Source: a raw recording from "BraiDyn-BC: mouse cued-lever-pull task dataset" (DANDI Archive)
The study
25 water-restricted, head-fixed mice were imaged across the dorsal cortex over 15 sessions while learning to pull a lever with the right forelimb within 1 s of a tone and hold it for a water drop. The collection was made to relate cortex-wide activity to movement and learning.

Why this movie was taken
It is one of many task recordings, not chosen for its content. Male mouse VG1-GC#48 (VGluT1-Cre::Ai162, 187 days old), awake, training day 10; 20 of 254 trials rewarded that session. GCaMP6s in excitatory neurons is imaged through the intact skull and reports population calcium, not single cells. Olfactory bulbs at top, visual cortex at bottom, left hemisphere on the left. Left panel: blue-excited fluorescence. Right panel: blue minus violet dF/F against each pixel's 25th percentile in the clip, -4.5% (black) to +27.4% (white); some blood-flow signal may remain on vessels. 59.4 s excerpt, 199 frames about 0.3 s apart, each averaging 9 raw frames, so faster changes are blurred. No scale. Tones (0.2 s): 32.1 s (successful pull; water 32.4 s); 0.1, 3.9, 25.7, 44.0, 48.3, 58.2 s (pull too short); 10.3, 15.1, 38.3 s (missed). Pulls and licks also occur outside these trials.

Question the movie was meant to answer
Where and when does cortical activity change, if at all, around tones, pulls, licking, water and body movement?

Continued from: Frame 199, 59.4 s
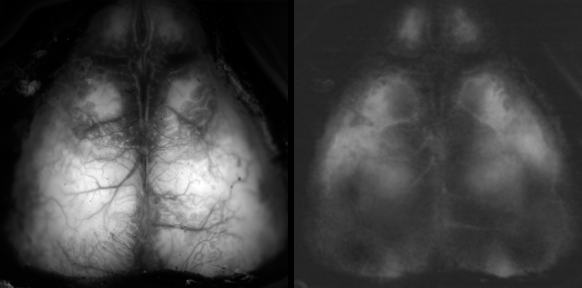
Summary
Excitatory neurons across both hemispheres switched between near silence and broad active bouts, usually within one to three seconds; GCaMP6s blurs each step. Bouts accompanied pulls after tones at 0.1, 3.9, 25.7, 32.1, 44.0, 48.3 and 58.2 s, and also recorded pulls with no tone near, as at 18.0, 20.9 and 52.6 s. Frontolateral, lateral somatosensory and usually paired medial sensorimotor populations rose together, probably combining forelimb, trunk, face and arousal signals. Many bouts ended front to back: frontal cortex dimmed first, visual cortex brightened late, then most areas fell steeply (19.8–20.1, 28.5–29.1, 45.9–46.2 s). Others ended in lateral, probably licking- or whisking-related cortex (2.1, 35.1, 50.4 s). Between bouts, visual or midline networks activated while sensorimotor cortex stayed dark (51.6, 55.8, 57.9 s). The olfactory bulbs followed cortex about 0.6 s late. Sharp midline vessel signal marked most lick onsets from quiet, probably as blood left the large veins, and it hid retrosplenial activity.

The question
The movie answers this largely for pulls, and only partly for tones, licks and water. Every pull, cued or not, brought or coincided with broad bilateral activation, seen in frames at 0.9, 4.5, 18.6, 27.6, 33.0, 40.5, 45.0, 48.9, 53.7 and 59.4 s. Quiet cortex matched very low body movement (near 3, 25, 31, 39, 43, 51 and 57 s). Missed tones at 10.3 and 38.3 s brought no surge. After the missed 15.1 s tone, during continuous licking, frontolateral and lateral somatosensory cortex rose from 15.9 s to pull-trial levels by 16.5 s, but the medial sensorimotor patches did not. Licks without a pull at 36.8 s brought a weaker broad rise. Movement, licking and arousal therefore look like the main drivers. Tone and movement overlap within the averaged frames, so a tone contribution remains possible. One reward (32.4 s) cannot isolate water, and left forelimb dominance was inconsistent: clear at 27.3 and 53.7 s, absent at 45.0 and 59.4 s.

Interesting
1. Retrosplenial and medial frontal populations rose together before movement-related cortex at 51.6 and 57.9 s, and weakly at 31.8 s, beside a dark sinus and with almost no body movement. Pulls followed within about a second. Similar bands at 50.7 and 56.4 s had no pull soon after, so I am moderately sure the signal is neuronal but unsure it is preparatory. In other work, dorsal cortex activity predicts self-initiated lever pulls seconds ahead (PMC9671502). Test whether these bands predict pulls across all trials, then silence retrosplenial cortex beforehand.

2. Visual cortex often peaked as frontal cortex dimmed (6.9, 19.2, 28.5, 45.6 s), but not after 33 or 49 s. It could reflect delayed arousal, eye movement or feedback. I am fairly sure of the order and unsure of the cause. Align activity to pupil, eye and body video, and repeat in darkness.

3. The olfactory bulbs stayed below reference as cortex activated (48.6, 58.5 s), recovered later, and often outlasted it. Sniffing may follow movement onset and outlast it, though slow blood signal could contribute. My confidence is moderate for the timing and low for sniffing. Record nasal airflow, and image GFP controls to measure the blood component.

